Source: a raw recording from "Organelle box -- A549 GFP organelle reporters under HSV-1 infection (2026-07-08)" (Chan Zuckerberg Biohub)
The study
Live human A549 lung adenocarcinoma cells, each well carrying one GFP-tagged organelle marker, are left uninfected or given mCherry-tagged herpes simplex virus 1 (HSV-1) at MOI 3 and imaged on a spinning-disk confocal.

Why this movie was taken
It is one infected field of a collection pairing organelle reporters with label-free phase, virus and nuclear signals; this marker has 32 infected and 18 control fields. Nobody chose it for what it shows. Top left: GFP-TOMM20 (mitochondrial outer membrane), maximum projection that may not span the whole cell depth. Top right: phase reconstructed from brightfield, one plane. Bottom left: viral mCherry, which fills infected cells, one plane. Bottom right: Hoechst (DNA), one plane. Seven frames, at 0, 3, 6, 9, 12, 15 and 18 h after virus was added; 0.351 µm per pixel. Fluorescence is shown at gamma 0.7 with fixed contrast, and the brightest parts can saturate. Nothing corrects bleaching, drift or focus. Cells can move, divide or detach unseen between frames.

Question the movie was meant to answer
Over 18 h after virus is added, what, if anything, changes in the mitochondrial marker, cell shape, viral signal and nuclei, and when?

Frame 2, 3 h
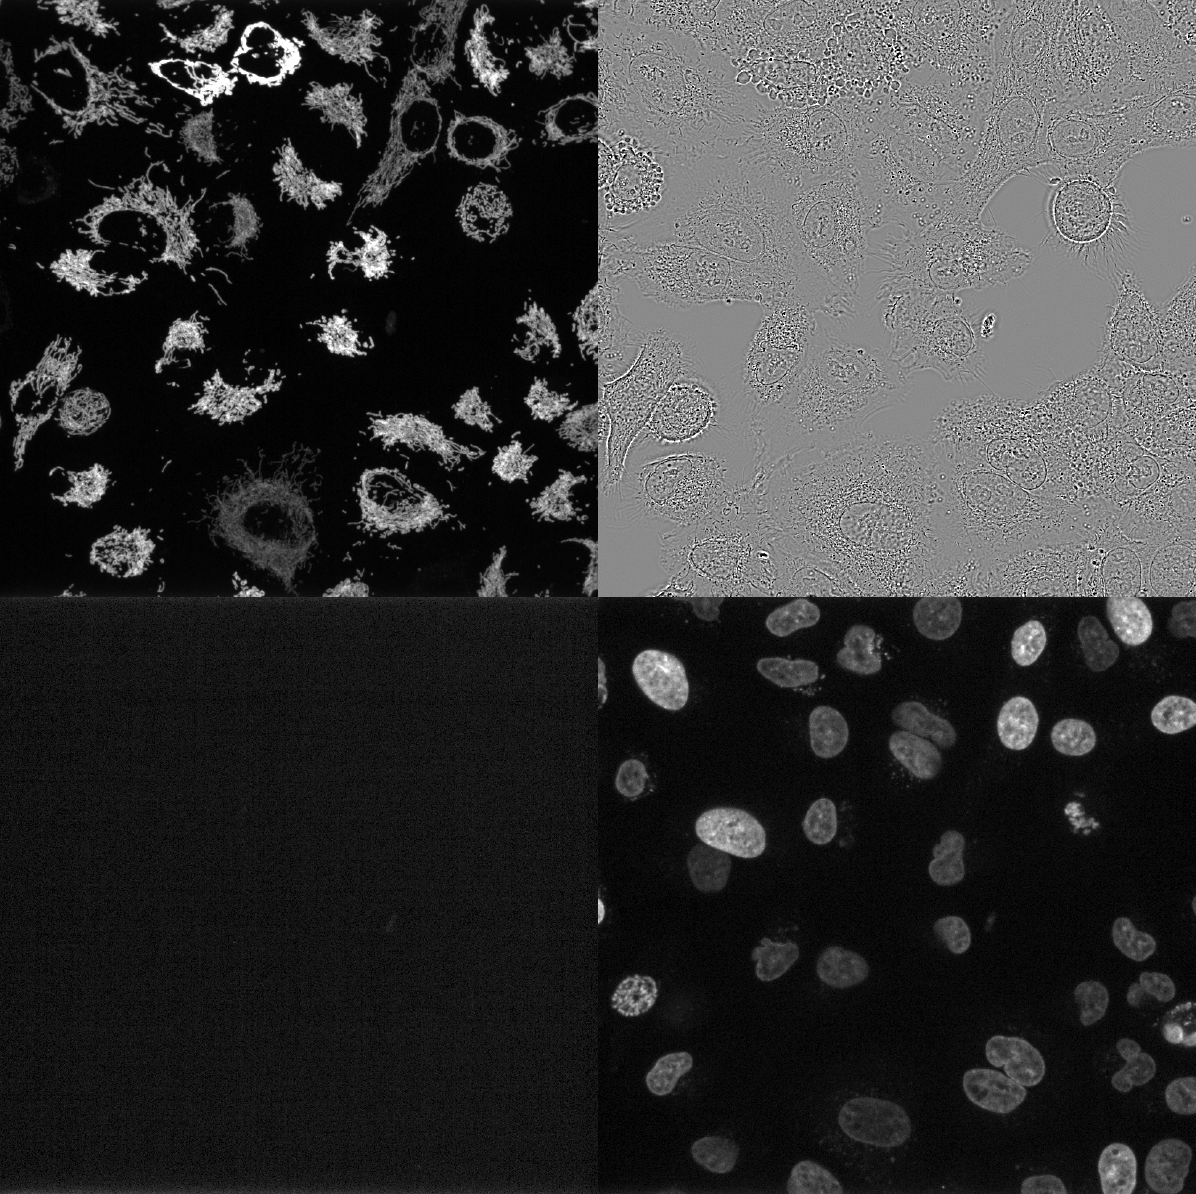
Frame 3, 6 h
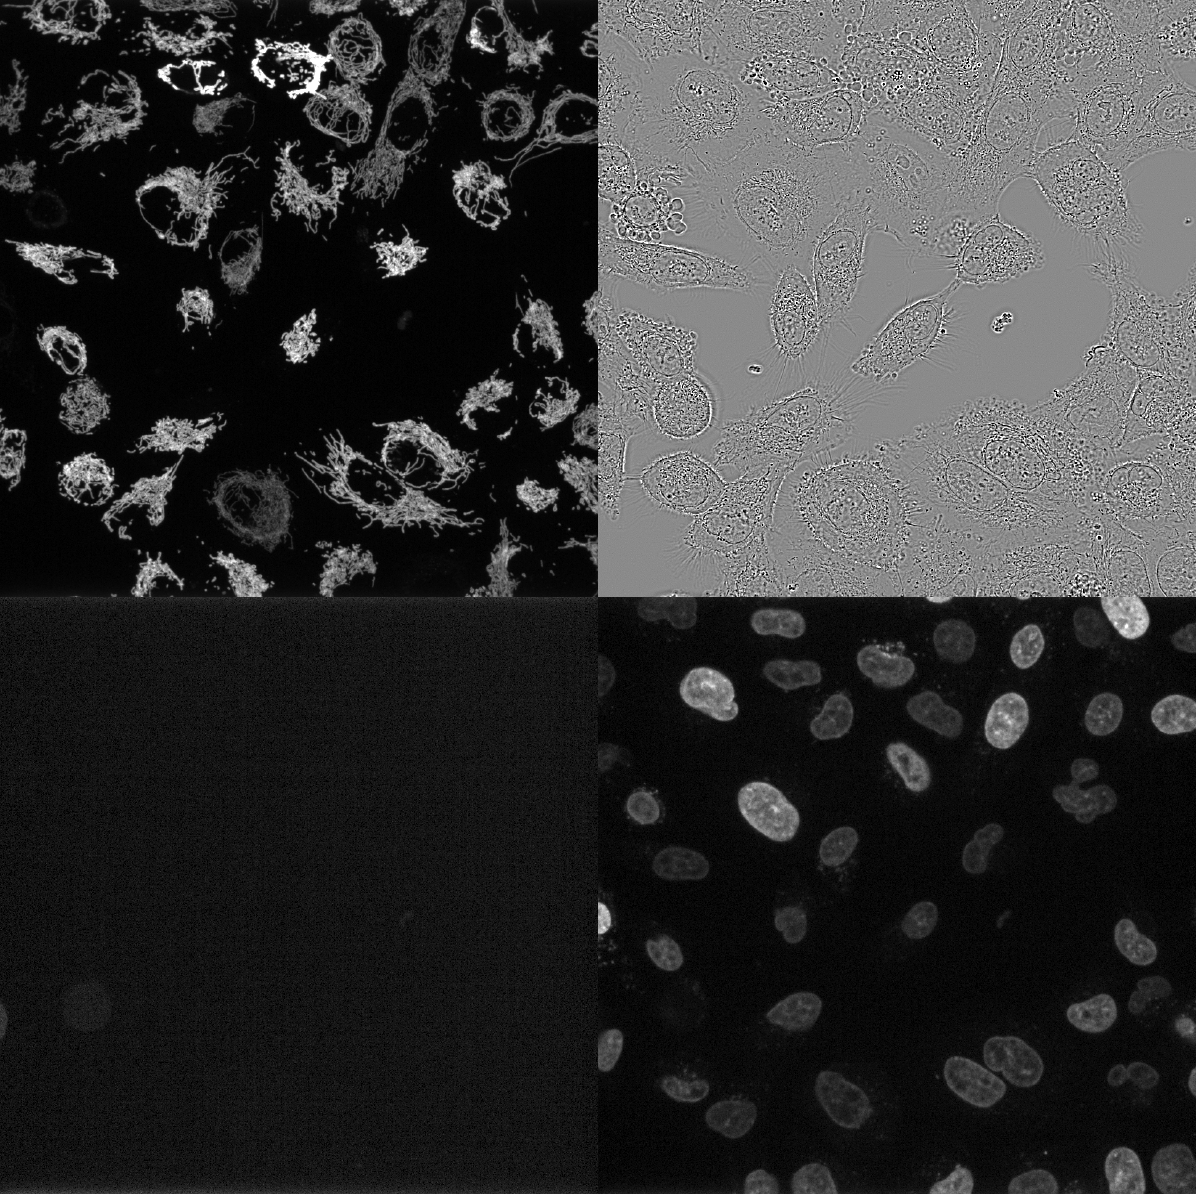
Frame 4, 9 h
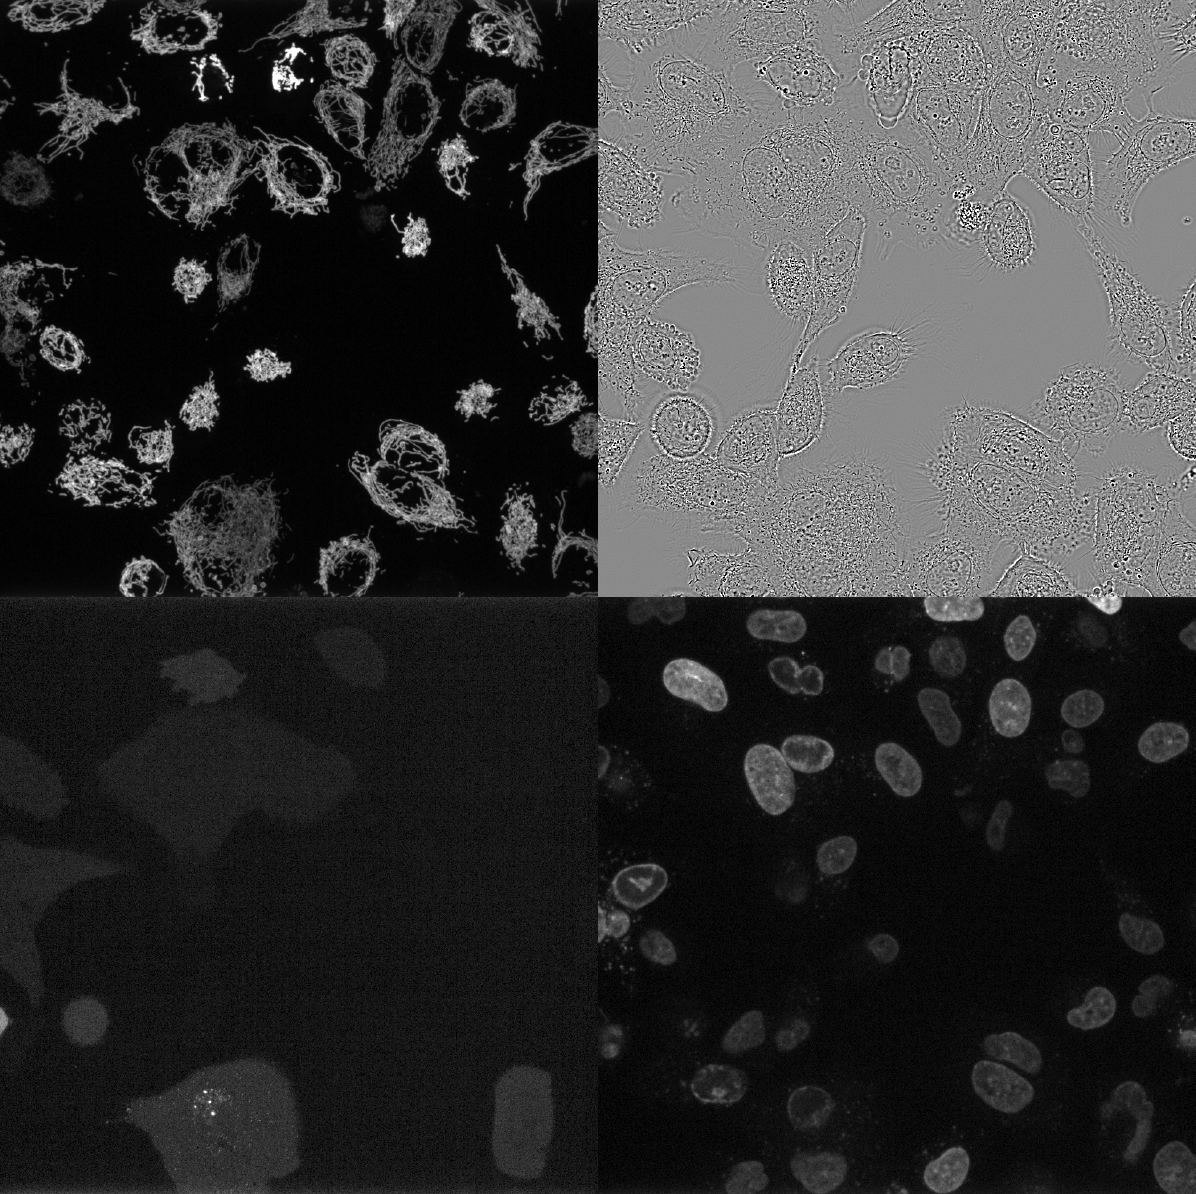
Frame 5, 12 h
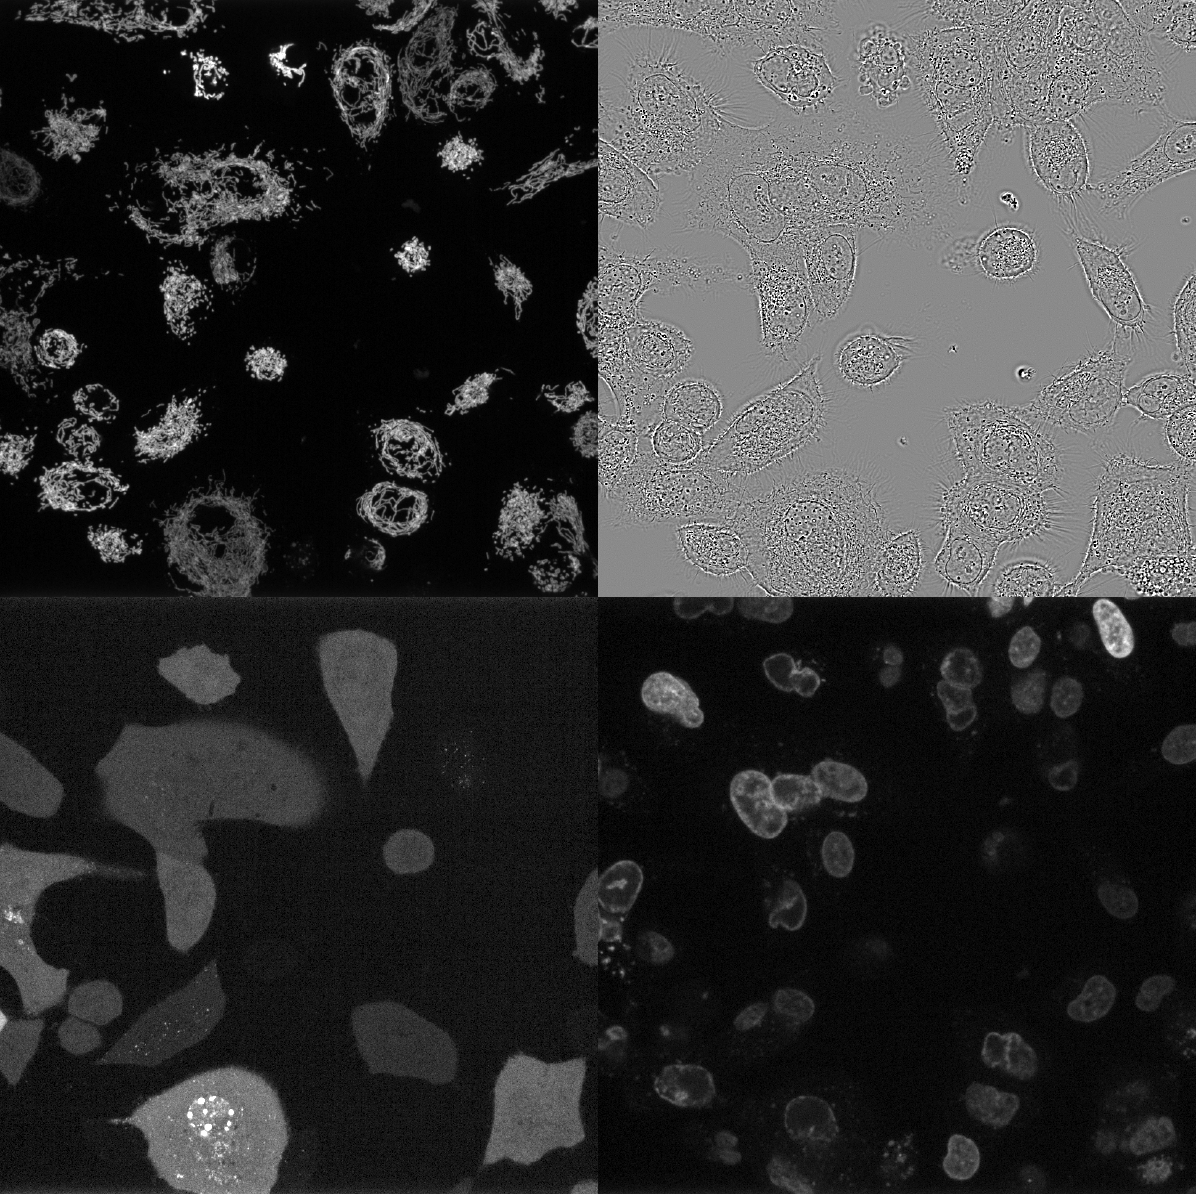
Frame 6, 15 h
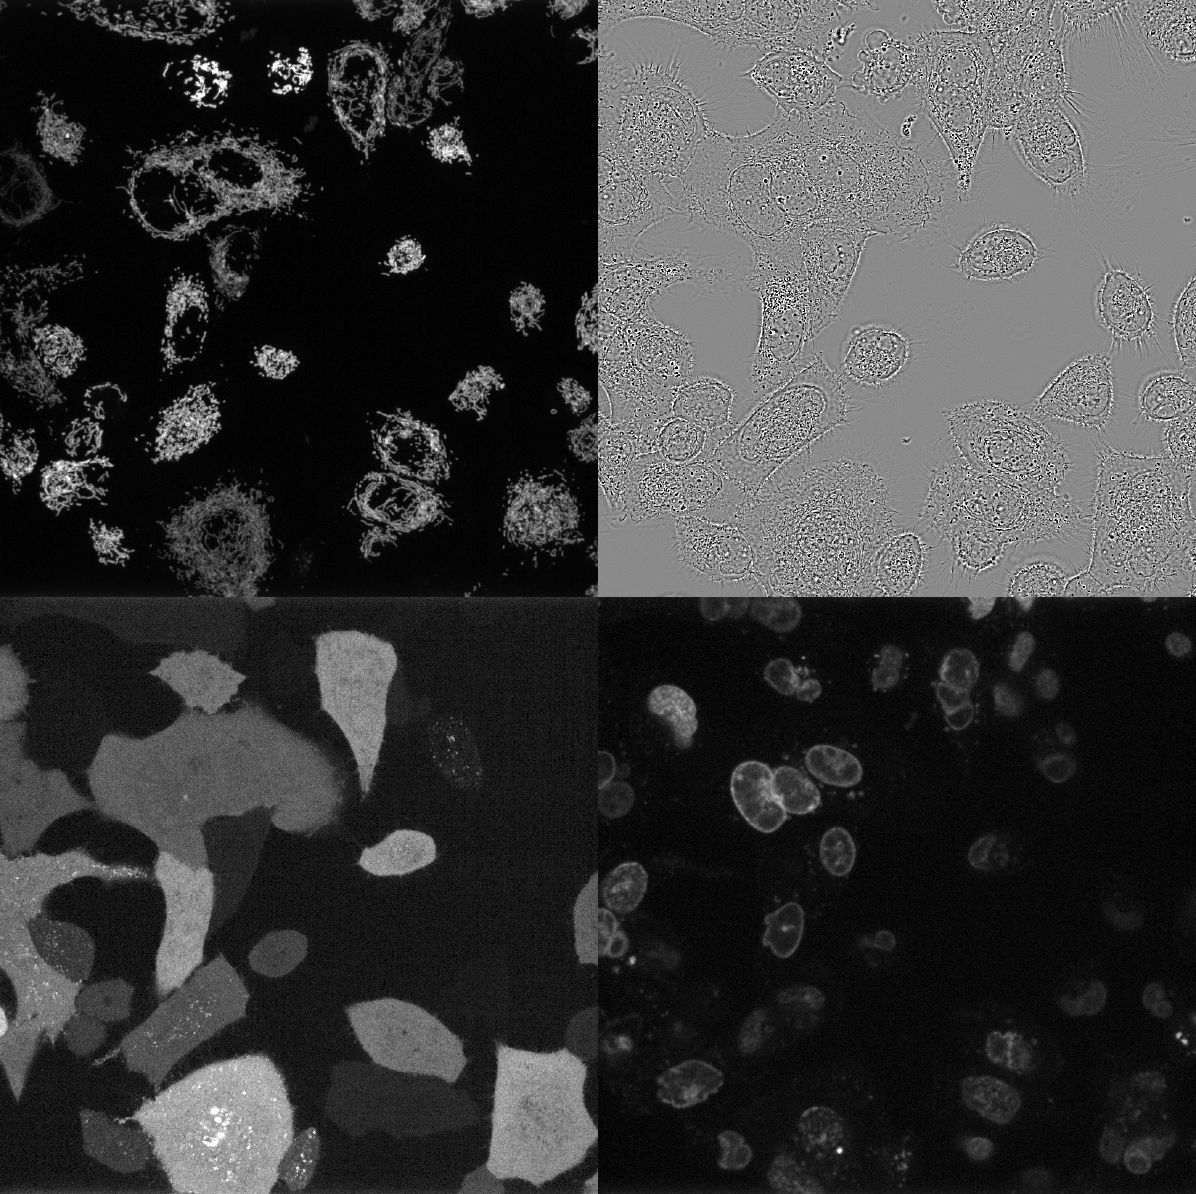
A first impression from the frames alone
Two-phase mitochondrial response: lengthening before most reporter, then fragmentation. Seen and measured in the notes: pieces per mitochondrial area fall by about a third by 9 h and then more than double by 18 h; two other infected fields share this, controls do not. Known: other work reports elongated mitochondria in HSV-1 infection. Inference: the first phase may be an early viral or innate-signalling response (reduced fission or stress-induced fusion), and the second late viral damage. Because lengthening precedes most reporter, it may include bystander signalling.

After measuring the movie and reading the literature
Mitochondria lengthen, then fragment as viral reporter appears
In lung cancer cells given herpes simplex virus 1, mitochondria tended to join into long threads by 6-9 hours and later break into short pieces, and in 66 of 83 followed cells the networks became more broken in the same 3-hour interval in which the virus's fluorescent protein became visible.

What cannot be tested comes first. No inactivated virus, matched inoculum or fission measurement exists here, so cause is open for both phases; and since 132 of 135 cell territories carry reporter by 18 h, bystander signalling cannot be separated from infection.

What is seen: mitochondria begin as short rods and clumps, form long threads around the nucleus by 6-9 h, and end as many short pieces at 18 h. Two fields from a second infected well repeat it; controls do not. Pieces per mitochondrial area fall 27-36%, then rise about 1.9-fold, in 3 of 3 infected fields and 0 of 3 controls, and this survives changes of threshold, brightness, noise and blur. One control drifts up by 32%, so the endpoint alone proves little. Followed from 0 to 18 h, 45 of 70 infected cells fall and then rise, against 31 of 97 control cells: a clear majority tendency, not a rule.

The sharper result comes from aligning cells to their own reporter. The networks become more broken in the interval when reporter appears in 66 of 83 cells; before onset the change is a coin toss, 67 of 134, as in controls, 274 of 544. Shuffling onsets within fields gives p=0.0005. At 12 h, reporter-negative cells are more connected than positive cells in the same frames in all three fields. Against this, the contrast is not significant at 9 h in any field nor at 15 h in one, the step weakens with a higher reporter threshold, and some automatic links look doubtful.

Could projection create this? GFP is a 2D maximum projection, and infected cells change shape. Overlap could contribute to phase one, and free-standing object length did not change. Visible long threads, nearly constant spread and an adjusted reporter effect at 12 h argue against it as the whole explanation. Focus and bleaching are shared within a frame.

So the observation stands. The interpretation is partly supported: the second phase tracks infection stage rather than clock time, but 'damage' is untested; the first may be an early infection response or an inoculum effect, and mock handling is undocumented.

Elongation is published, nearest in PMC11045090, where it is the late state; fragmentation too. Staging by reporter in fibroblasts gave longer networks late. What I did not find is both states in sequence in one cell line, with the second at reporter onset. Matched mock, inactivated virus, low MOI and 3D stacks would decide.

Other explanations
1. Inoculum, medium or mock-handling difference causes phase 1 (about 22%). For: the shift is broad and the record gives no mock details. Against: baselines match at 0 h (AUC 0.53). Cannot explain phase 2's staggered onset. Not testable here.

2. Projection and cell rounding: mitochondria spreading over or around the nucleus change overlap in the maximum projection, so separate threads may merge or separate in 2D (about 17% as main cause of phase 1, 8% of phase 2). For: crescent clumps become rings; free-standing object length did not change. Against: long individual threads are visible; territory spread hardly changes (4.67 to 4.37 in main); the reporter effect at 12 h survives adjustment for brightness, area and spread (3.2, CI 2.0-4.4).

3. Focus, bleaching or threshold artefact (about 4%). For: GFP dims 24-39%. Against: checks, and the same-frame contrast at 12 h.

4. Bystander signalling causes phase 1 (about 10-15%). For: it precedes reporter. Against: almost no uninfected bystanders; 3 negatives at 18 h cannot decide.

5. General late toxicity causes phase 2. Possible as a mechanism; the step comes when reporter is first faint, often 6-9 h before the last frame.

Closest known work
Nearest: PMC11045090 (opened, passages). HSV-1 in MEF and Vero: mitochondria elongate at 8-12 hpi (2.0 to 2.9 µm). Same: elongation. Differs: elongation is its late state, series ends at 12 h, and its cryo-SXT counts suggest fragmentation then fusion, the opposite order.

PMC7948757 (opened, passages). Fibroblasts, TOM20, two-colour timestamp virus, 3.5-9.5 hpi: networks lengthen at gC-positive late stages. Nearest for staging by reporter; opposite direction at late expression.

PMC6132932 (opened, passages). HaCaT: fission already at 2 h, complete fragmentation at 48 h; no elongation phase.

PMC9262197 (opened, passages). Cryo-SXT: elongated, branched mitochondria in infected cells; no later fragmentation in passages read.

PMC8609356 (opened, passages). THP-1: fragmentation; suggests human versus mouse explains conflict with hyperfusion.

PMC13585023 (opened, passages). Preprint: OPA1 cleavage and MFN2 loss, smaller mitochondria; candidate for phase 2; no early elongation in passages read.

PMC11369692 (opened, passages). Live MEF imaging, perinuclear condensation; no such sequence.

PMC9366835 (opened, passages). HCMV: late fragmentation.

LEFT AS NEW: elongation followed by fragmentation in one human cell line, with the second step falling at each cell's reporter onset. Only open-access text was searched.

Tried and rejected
- Length of unbranched free-standing mitochondria: no change (7-8 px). This counts against literal 'lengthening' measured on single objects; lengthening rests on connectivity and on eye.
- Net 0-18 h change as evidence of phase 2: insufficient, because control A7 drifts similarly.
- Hoechst rim/core ratio to show that reporter-negative cells are infected: too noisy.
- Bystander test: only 3 negative territories at 18 h.
- Negative vs positive at 9 h: not significant in 3 of 3 fields; C6 not at 15 h. In the tracked C6 cells at 18 h the contrast reverses, with very few negatives.
- Higher reporter thresholds weaken the onset step.
- Tracking: territories are watershed regions, links automatic; in a 12-track montage some links looked doubtful and neighbours share windows. Only 70 full infected tracks.

